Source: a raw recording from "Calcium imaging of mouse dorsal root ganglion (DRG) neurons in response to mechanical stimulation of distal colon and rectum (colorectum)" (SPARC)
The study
The authors harvest colorectum, spinal nerves and attached T12 to S1 DRGs from mice, keep them in warm Krebs solution, and stimulate the colorectum by distension, mucosal shear and chemicals, to characterise the chemosensitivity of its sensory neurons and map where they lie in the ganglia.

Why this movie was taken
It is one of many such recordings, not chosen for what it shows and possibly uneventful. L2 DRG, female mouse, 29.9 weeks, saline group. VGLUT2 sensory neurons express GCaMP6f (brighter when calcium rises); only a small share serve the colon. The stimulus, read from the file name, is probably graded distension (15 to 60 mmHg steps); onset times are not recorded. Top: widefield fluorescence, reduced in size. Bottom: same field, aligned, each spot's rise over its baseline relative to its surroundings (black none, white 4%), lightly smoothed; it hides field-wide changes, and focus shifts, movement or debris can light it up. Rings or crescents are probably dust. 175 frames, one in 12 of 2100, so brief events can be missed; no time stamps (complete recordings last about 30 to 35 s) and no scale.

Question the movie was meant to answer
Do any neurons in this ganglion change their calcium signal during the recording, and if so which, when and for how long?

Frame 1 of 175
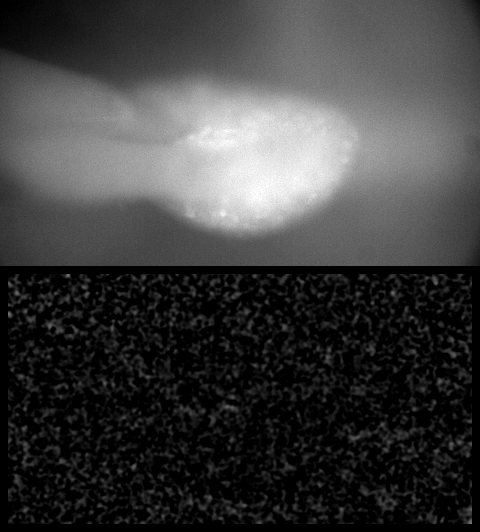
The L2 dorsal root ganglion holds the cell bodies of sensory neurons. Each sends one axon branch to the periphery and another to the spinal cord, so a stimulus in the colorectum travels as spikes past the soma. Spikes that invade the soma open voltage-gated calcium channels and GCaMP6f brightens; in a similar preparation one spike raised somatic fluorescence by more than 3%, fading within 1 to 2 s [PMC6513768]. Wall stretch probably opens mechanically gated channels in the afferent endings, and graded distension would recruit low-threshold afferents first, then high-threshold ones. Mouse colorectal afferents lie mainly in T13 to L1 ganglia, reached through the splanchnic nerves, and in L5 to S1 ganglia, reached through the pelvic nerves [PMC6513768, PMC6288476]. L2 lies between these groups, so few responders, or none, would be expected.

Here the swollen, bright ganglion tapers into a paler, axon-filled trunk, with another nerve or root bundle beside it. Individual somata stand out along the free margin and in a cluster near the trunk; deeper ones merge into scattered glow. Their brightness reflects indicator content, resting calcium and depth together, so a bright cell is not necessarily firing. The change map shows speckle everywhere and only a faint streak at the cluster's edge and another near the tip, so no neuron is detectably above its baseline yet.

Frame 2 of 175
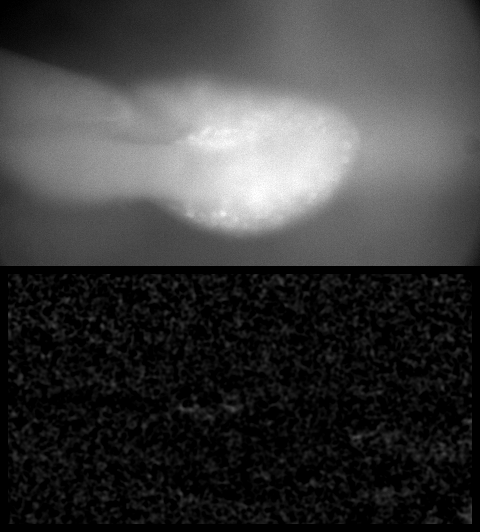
The ganglion's neurons stay at resting calcium over this interval, about 0.2 s if the recording has the usual length, with no soma rising clearly as a discrete spot. The only structure above the speckle is a pair of faint streaks along the edge of the soma cluster near the trunk, with a weaker smear at and beyond the ganglion's free tip. Traces of both were already present in the first frame.

A firing neuron should fill a compact, cell-sized spot. Thin streaks that follow a bright border, and a smear that extends past the tissue, fit a slight shift or focus change of the ganglion better. Weak activity in a few clustered cells cannot be excluded, but it would need to persist as round spots to be convincing. Either the stimulus has not yet begun or it has not recruited any L2 afferent visible here; the frames cannot say which.

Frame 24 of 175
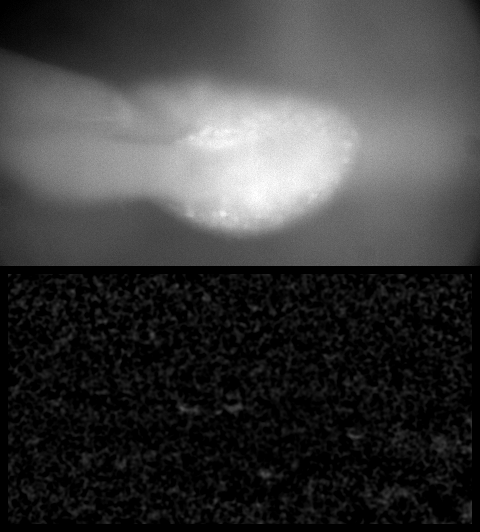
One neuron, or a small group, in the bright body of the ganglion toward its lower margin may have raised its calcium. A faint, compact spot, roughly cell-sized, emerges over frames 15 and 16 and is still there at frame 24, so it has lasted nearly 2 s if the recording has the usual length. It stays within about a tenth of a cell diameter of one place, and the ganglion holds its position as the spot appears, so a shift of the tissue does not explain it well. The rise is only about 0.6%, whereas a single spike in a comparable preparation gave more than 3% [PMC6513768]. If it is a neuron, it is probably deep, its signal diluted by glow from overlying somata. A slight local focus change or a particle resting over the tissue could look similar, and no other recorded sign of distension accompanies it.

The streaks along the soma cluster and the tip's crescent keep their places and thin shapes throughout. Similar streaks appear in recordings of this ganglion at other focal depths, as fixed dust would produce and different neurons would not. No other soma has risen, so any activity so far is sparse.

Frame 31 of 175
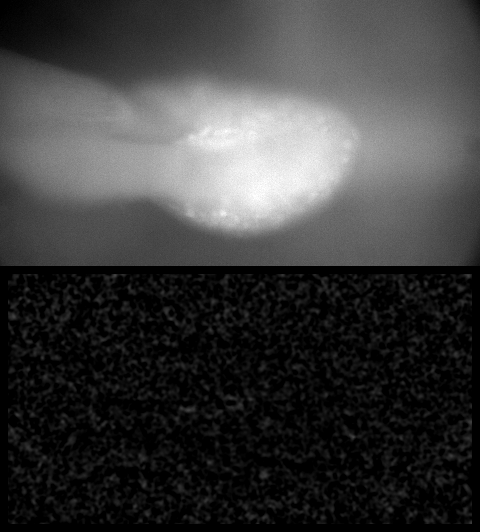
The ganglion shifts slightly from about frame 25, by less than a tenth of a soma's width, and the candidate neuron sinks back toward baseline over the same interval. Two other recordings of this ganglion, at other focal depths, begin to shift at the same frame. Chance bath currents would hardly repeat so exactly, so this is probably the first pressure step, felt at the ganglion through its attached nerves.

The tip's crescent disappears and the streaks along the soma cluster grow fainter as this happens, as fixed dust should when the tissue changes place. The candidate behaves differently. Its spot is clear through frame 27 and only a faint trace by 31, but it began nearly 2 s before the shift, while the ganglion was still. Movement may have hastened its fading but cannot easily have produced its rise.

If the spot is a neuron, this timing suggests brief spontaneous firing followed by calcium extrusion, not a response to stretch. No soma brightens as the presumed step begins, so recruitment of a distension afferent is not shown.

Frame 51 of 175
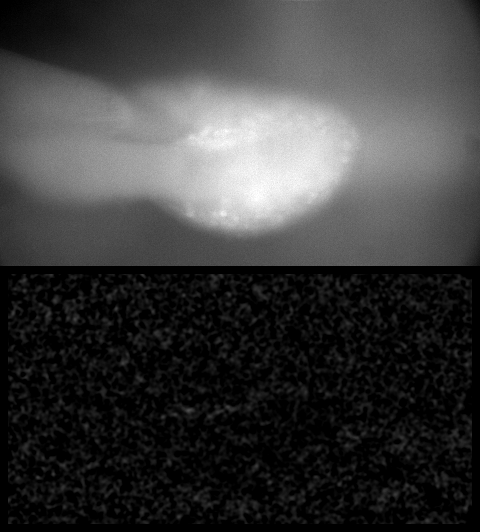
The ganglion's neurons stay near resting calcium while the first displacement is held and then released, about 4 s if the recording has the usual length. The tissue keeps its new position until about frame 49, then moves part of the way back. The displacement has lasted about 24 frames, or nearly 5 s, matching the 5 s pressure steps this preparation is known for [PMC6513768], so the lowest step has probably come and gone.

The candidate near the lower margin of the bright body fades into the speckle by about frame 37 and does not reappear. A slowly adapting distension afferent should keep firing while pressure is held, so this cell, if it is one, does not behave like one.

The only repeated signal lies along the soma cluster near the trunk. It forms short crescents at frame 34, weakens by 38, and strengthens again from about 48 as the tissue moves back. It follows the cluster's edge and never fills a round soma, so displacement against fixed dust remains the better explanation, although weak firing there cannot be excluded.

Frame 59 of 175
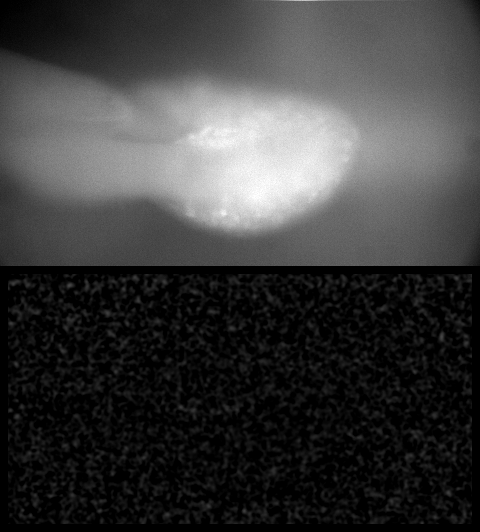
The ganglion's neurons show no convincing calcium rise over this interval, about 1.5 s if the recording has the usual length. The tissue first rests between displacements, then begins a second one at about frame 57, larger than the first. The streaks along the soma cluster stand out from frames 52 to 57, with a small crescent near the free tip, and both nearly sink into the speckle by frame 59.

This repeats the first cycle: the marks return as the ganglion comes back and fade together as it moves off. Position, not firing in separate neurons, therefore explains them. The candidate near the lower margin does not return with them, although the tissue has moved back toward the position at which it appeared, which again separates it from movement.

The other recordings of this ganglion start their second displacement within a frame or two of this one, so it probably marks the next, higher pressure step. No soma brightens at its onset, so afferents with somata in clear focus here are not being recruited.

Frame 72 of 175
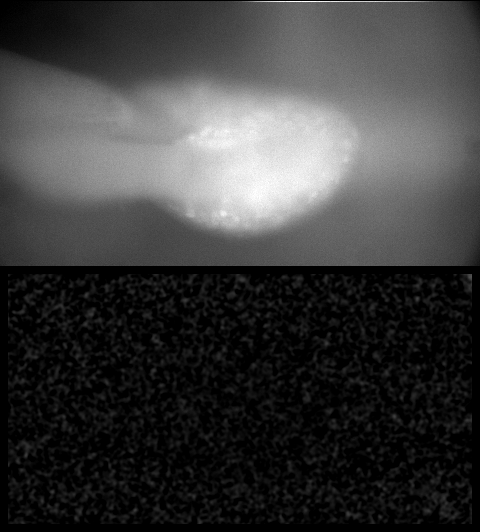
The ganglion's neurons stay at resting calcium while the second displacement is held, about 2.5 s if the recording has the usual length. The streaks along the soma cluster and the crescent at the free tip stay absent, as they should while the tissue is away from its earlier position. No cell-sized spot rises anywhere, including at the earlier candidate near the lower margin.

This silence is informative because it probably falls within a pressure step. Somata along the lower and free margins stay as sharp as before, so focus does not explain it. In a comparable preparation one spike raised a soma's GCaMP6f signal by more than 3% and the signal took 1 to 2 s to return [PMC6513768], long enough to span several sampled frames, so even an isolated spike in a superficial cell would probably show. Deeper neurons could still fire weakly beneath the glow of their neighbours. The second step is therefore not driving detectable firing in the L2 neurons visible here.

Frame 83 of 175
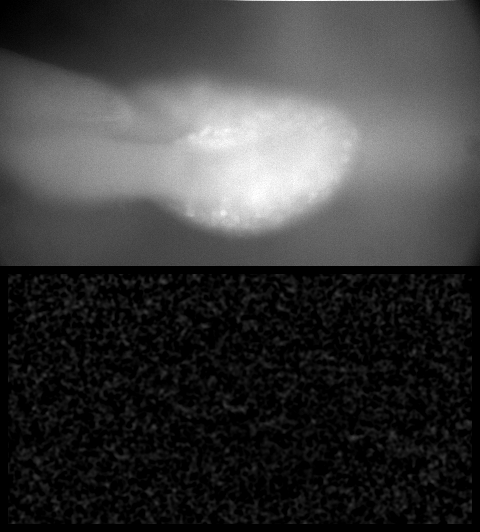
The ganglion's neurons remain at resting calcium through the rest of the second displacement, about 2 s if the recording has the usual length. No cell-sized spot rises and persists, and the earlier candidate near the lower margin stays silent.

At about frame 82 the tissue springs back. Its return takes one or two frames and comes about 24 frames after the displacement began, the same duration as the first, and the other recordings of this ganglion return within two frames of it. An abrupt start, a fixed hold and an abrupt end suit a valve-controlled pressure step better than drift or irregular bath flow.

With the return, short crescents along the lower edge of the soma cluster and near the tip, together with a few weak streaks deeper in the ganglion, emerge just above the speckle. They are the marks seen whenever the tissue is near this position, so firing is unlikely. Nearly halfway through the recording, no L2 neuron visible here shows sustained or stepwise discharge, either with pressure probably applied or on its release.

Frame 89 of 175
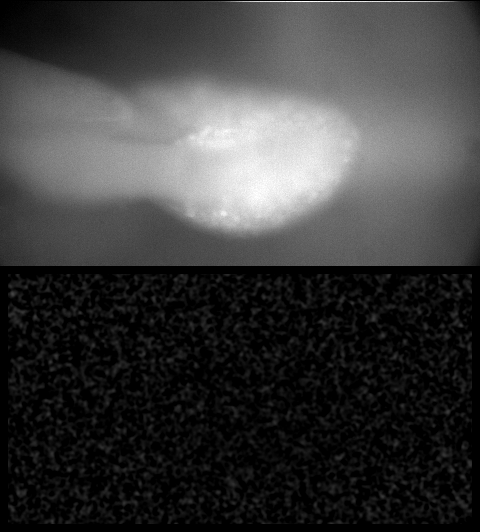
The ganglion's neurons stay at resting calcium in the pause between displacements, about 1 s if the recording has the usual length. The crescent along the lower edge of the soma cluster near the trunk outlasts a single frame: it lengthens, is clearest at frames 85 and 86, weakens by 88, and is gone by 89.

Its duration alone would suit a short burst followed by calcium clearance, but its shape and timing do not. It spans the edge of several cells as a thin line, never fills a round soma, lies where the streaks lay in the previous pause, and vanishes just as the tissue starts to move off again. Fixed dust seen against a shifting ganglion explains all of this.

The pause would also be the time for an off-response, a burst as the colon empties and its wall recoils. No cell rises, so the end of the presumed second step excites no visible neuron, and recruitment by distension is still not shown.

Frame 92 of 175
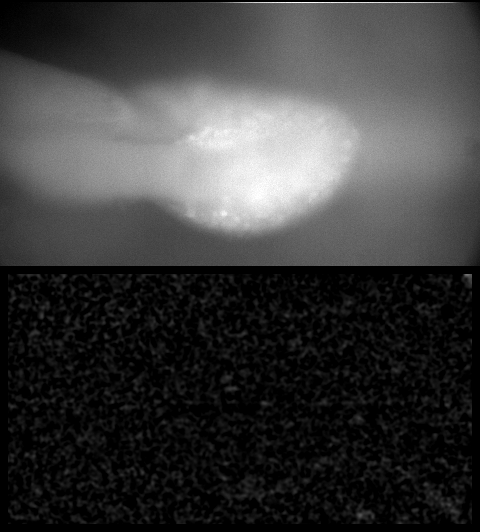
The ganglion moves off for a third time, starting at about frame 89 and complete by about 91, while its neurons stay at resting calcium. The onset comes about 32 frames after the second, as the second came after the first, or about 6 s if the recording has the usual length, and the shift is larger again. Regular spacing and growing size are what a graded pressure series should produce if the filling colon tugs on its nerves, and the other recordings of this ganglion move at the same frame. Distension is therefore probably stepping up now, although no pressure trace confirms it.

Faint patches strengthen from frame 90 in the cell-free bath beyond the lower margin and at the far corner of the field. No neuron lies there to fire, so they are fixed shading and dust displaced by the alignment. The weak marks at the upper edge of the soma cluster and the haze along the lower margin arrive with them and do not fill a round soma, so they are poor evidence of firing.

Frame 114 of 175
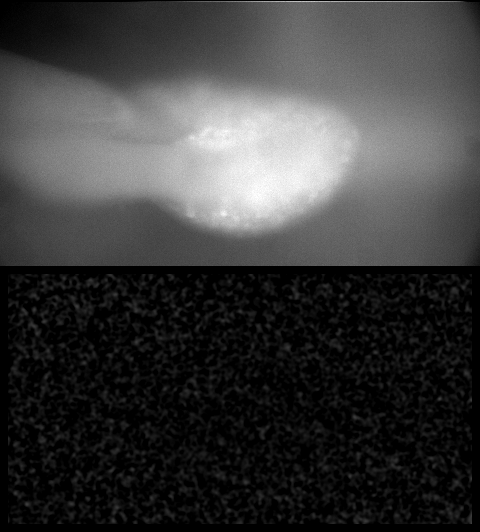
The ganglion's neurons remain at resting calcium while the third displacement is held and then released, about 4 s if the recording has the usual length. No round, cell-sized signal builds up. The weak mark at the upper edge of the soma cluster lasts with fading strength to about frame 112, and a small mark at the free tip recurs over the same stretch, but neither fills a soma.

A thin line crosses the trunk and is clearest at frames 105 and 110. Volleys in axons can raise axonal calcium, but such signals should follow the curved fibres into the ganglion, whereas this line is straight and also crosses the cell-free bath. It is probably a fixed camera row displaced by the alignment.

The patches outside the ganglion, the line, the marks and a haze along the lower margin all clear by frame 114, as the tissue moves back at about frame 113. The hold again lasts about 24 frames. A third, probably higher pressure step has therefore passed, and no neuron stands above baseline during it or after it.

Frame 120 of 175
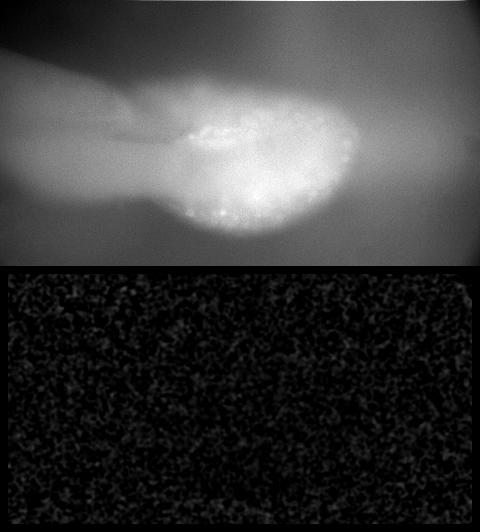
The ganglion's neurons stay at resting calcium over this interval, about 1 s if the recording has the usual length. The tissue rests in the pause after the third displacement. No soma rises as a compact spot, neither in the cluster near the trunk nor along the lower and free margins, and the speckle over the ganglion is no stronger than over the trunk or the cell-free bath.

A faint line returns at the far corner of the field, off the tissue, from about frame 118, so the tissue is still creeping slightly, but its somata stay as sharp as before and no firing accompanies it. With these superficial cells in focus, a strong after-discharge in one of them should be visible. Its absence argues against a neuron that was driven during the third step and kept firing, and against a burst as the pressure fell, though deeper responses could still be missed.

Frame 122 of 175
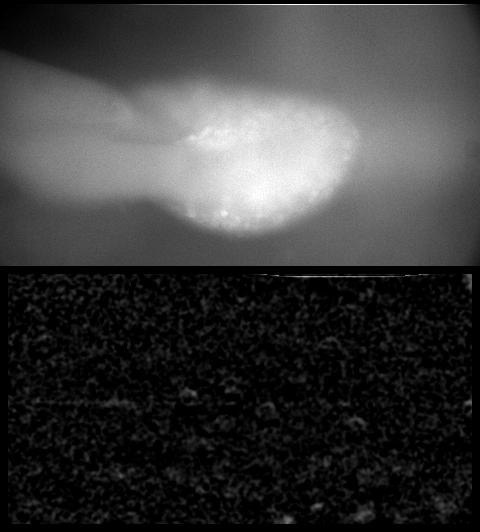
The ganglion makes its fourth and largest displacement at frame 122, and this movement rather than neuronal firing probably explains the new signals. It starts about 32 frames after the third, the same spacing as before, and within a frame of the other recordings of this ganglion. It carries the tissue by roughly a quarter of a soma's width. The highest pressure step is therefore probably being applied, tugging harder on the ganglion through its attached nerves.

Several faint arcs appear together, at the cluster's trunk-side end, in the ganglion's body and near its free margin. They are mostly open on the same side and none fills a soma, while patches also rise in the cell-free bath. Other recordings of this ganglion show arcs at the same places in the field although different cells are in focus, so these are dust displaced against the tissue and not independent neurons. The somata do not clearly lose focus, but weak calcium responses beneath the arcs are now harder to detect.

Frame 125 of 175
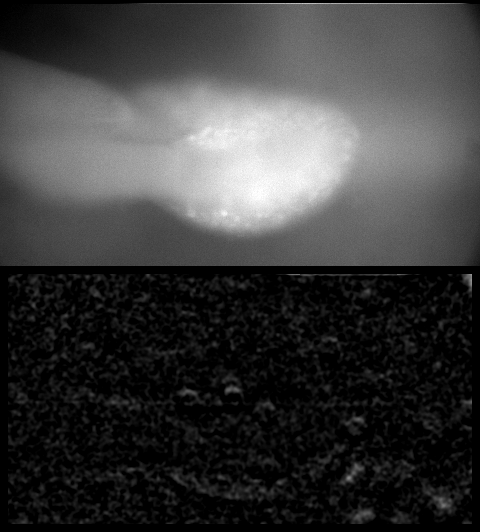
The ganglion's neurons still show no convincing calcium rise over about 0.6 s, if the recording has the usual length. The one compact bright signal is not a neuron: it travels through the cell-free bath beyond the lower margin toward the free tip, changing place from frame 122, slowing by 125 and spreading as it fades. Calcium in a soma stays put, so this is probably a particle in the Krebs solution. It sets off as the ganglion is displaced and slows as the tissue comes to rest, so the same pull has probably stirred the bath. Flow as the cause of the displacement is less likely, because it would have to repeat at the same moment in separate recordings.

The two arcs at the trunk-side end and upper edge of the soma cluster strengthen by frame 123 and persist. Each keeps a dark gap beneath it and never fills a round soma, while a thin band appears along the ganglion's lower margin at the same time. Displaced dust and borders explain this better than neighbouring cells firing together, although weak firing in the cluster could be hidden. Recruitment by distension is still not shown.

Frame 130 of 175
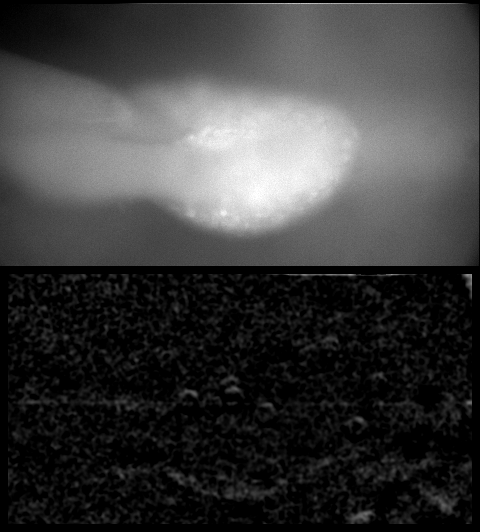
The ganglion's neurons still show no convincing calcium rise over about 1 s, if the recording has the usual length, and the tissue is held in its displaced position, probably by a maintained pressure. The arcs at the soma cluster hold their places, and another at the free margin sharpens through frames 128 and 129. They persist long enough for sustained firing, but similar faint arcs, open on the same side, now appear in the cell-free bath beyond the upper margin and tip, where no neuron lies. That strengthens the case for fixed dust displaced against the tissue, although weak firing beneath an arc cannot be excluded.

The particle near the lower margin is gone by frame 126, while a dark patch drifts through the bath beyond the tip, consistent with fluid still moving. The thin line over the trunk is straight, lies at mid-height of the camera field and partly resumes beyond the ganglion, so it is a displaced camera row rather than axonal calcium. Superficial somata do not brighten in the step-locked way expected of a strongly driven afferent.

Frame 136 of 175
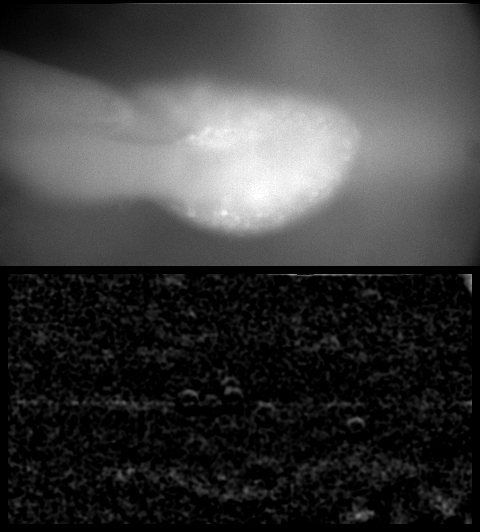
The ganglion's neurons still show no convincing calcium rise over about 1 s, if the recording has the usual length, and the tissue holds its displaced position. The arcs at the soma cluster and free margin keep the same shape and nearly the same strength, now about 2.5 s after they strengthened. Firing neurons could hold a plateau that long, but several cells doing so while each lights only one edge is unlikely.

A few compact patches within the band along the lower margin deserve more care, because they lie among real somata and brighten by about 1%, more than during the second and third displacements. A pressure-graded afferent could do this. Yet each bright patch has a dark partner beside it, and their brightness also followed the tissue's position in the pauses, when pressure was presumably off. Bright cells moving against a steep edge is therefore the better explanation, although a weak response there cannot be excluded.

The line across the trunk dims around frames 132 and 133 and strengthens from 134, but stays straight and crosses the bath too, so it is not an axonal volley.

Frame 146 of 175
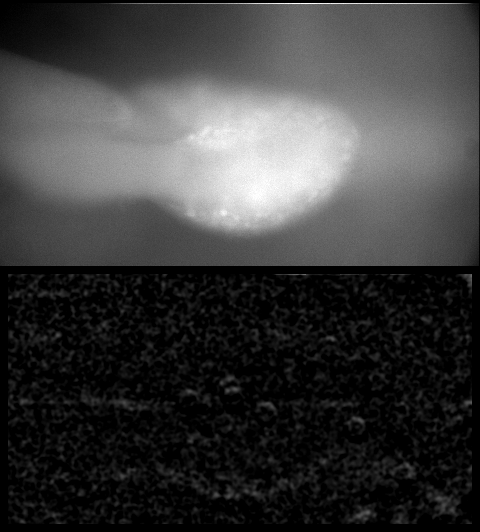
The ganglion's neurons stay at resting calcium through the rest of the fourth displacement, about 2 s if the recording has the usual length, and the tissue begins to move back at the very end. The arcs at the soma cluster and free margin hold their places through frame 144. By 146 the trunk-side arc and the free-margin arc have weakened, together with the line across the trunk, the band along the lower margin and the patch at the far corner of the bath. Calcium clearance could dim firing cells, but it would not dim cell-free bath at the same moment.

The hold has lasted about 24 frames, like the three before it, so this is probably the release of the last and highest pressure step. The arc in the ganglion's body is still clear at 146 and a faint arc shows in the bath beyond the lower margin, as expected of dust seen from a position partway back. No soma has stood out during the whole hold as a neuron driven by noxious distension should, so recruitment in this focal plane is not shown.

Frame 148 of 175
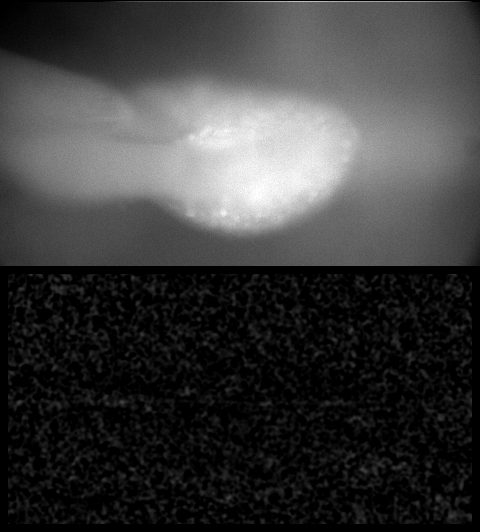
The ganglion has moved most of the way back from its fourth displacement, and its neurons read as resting again. In about 0.4 s, if the recording has the usual length, the arcs at the soma cluster, in the ganglion's body and at the free margin weaken together through frame 147. By 148 they are lost in the speckle apart from faint traces at the trunk-side end and free margin.

GCaMP6f somata in a comparable preparation take 1 to 2 s to return to baseline after a spike [PMC6513768], so this fall is faster than calcium clearance would normally allow. The patches in the cell-free bath and the band along the lower margin fade on the same schedule, while the alignment shift also shrinks. That supports the displacement reading for the arcs, which lasted about 5 s.

No soma stays bright once the arcs clear. Calcium left over from strong firing beneath them should still be visible at this moment, so there was probably no vigorous discharge hidden there; a weak response could still have been masked.

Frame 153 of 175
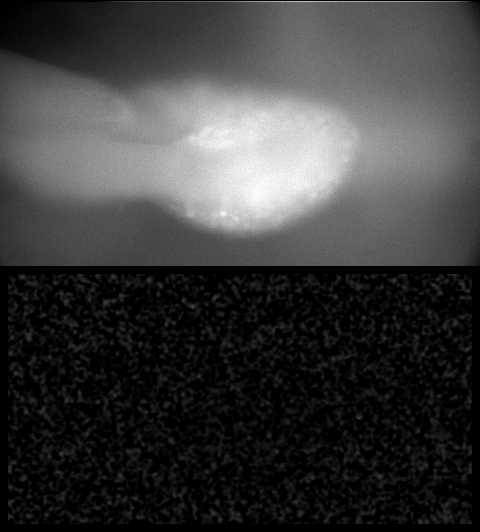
The ganglion's neurons stay at resting calcium over about 1 s, if the recording has the usual length, and the tissue finishes settling back. The last traces at the trunk-side end of the soma cluster and at the free margin sink into the speckle by about frame 150. The line across the trunk and the patch at the far corner of the bath fade to almost nothing over the same frames, as expected if a shared displacement rather than firing produced them. Its quick recoil followed by a slower creep suits a nerve and ganglion relaxing after the pull on them ends.

Somata in the cluster and along the lower and free margins remain sharp, and none stands above its baseline. This argues against a lingering calcium plateau or after-discharge following what was probably the strongest distension. Deep or weak firing could still be missed, and recruitment by distension is still not shown.

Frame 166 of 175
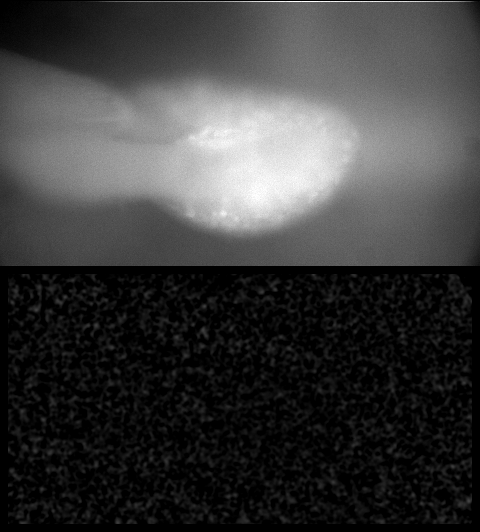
The ganglion's neurons stay at resting calcium over this interval, about 2.5 s if the recording has the usual length. No soma rises as a compact spot in the cluster near the trunk, along the lower and free margins or at the early candidate's site, and the speckle over the ganglion is no stronger than over the trunk or the cell-free bath.

The tissue is almost still and its somata keep their usual sharpness, so this is one of the cleanest stretches for reading them. No further displacement comes, although a fifth would have been due at about frame 154 at the earlier spacing, so the presumed pressure series has probably ended at four steps. The quiet makes a delayed or slowly building discharge in the superficial neurons unlikely. It does not show that L2 neurons as a whole are insensitive to distension: colonic afferents may be absent from this focal plane or too deep to see.

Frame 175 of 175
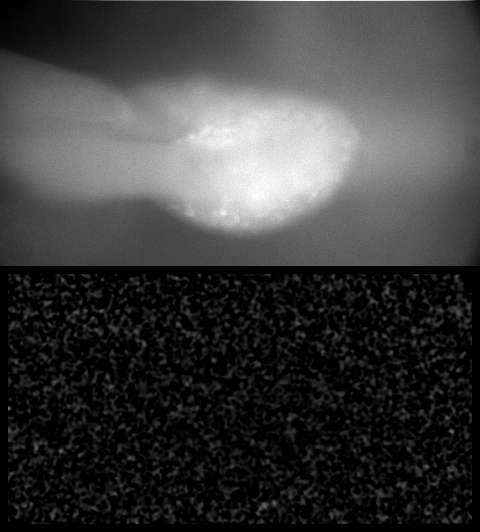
The ganglion's neurons finish the recording at resting calcium, after about 1.5 s more if it has the usual length. No round, cell-sized signal builds up; a faint streak at the cluster's lower edge around frames 173 and 174 marks a last small shift of the tissue. In frame 175 the speckle strengthens equally over the ganglion, trunk and cell-free bath, as it did in frame 1, so it is probably an end effect of smoothing over time rather than many neurons firing.

Over the whole movie, no neuron shows a convincing response to four displacements that probably mark four pressure steps, at about frames 25, 57, 90 and 122. The best candidate, the spot near the lower margin of the ganglion's body from about frame 16 to 32, lasted roughly 3 s and never returned. It began before the first step, so if it was firing, it was probably spontaneous. Colonic afferents may be absent from this plane, deep or too weakly driven, so this does not show that L2 neurons ignore distension.

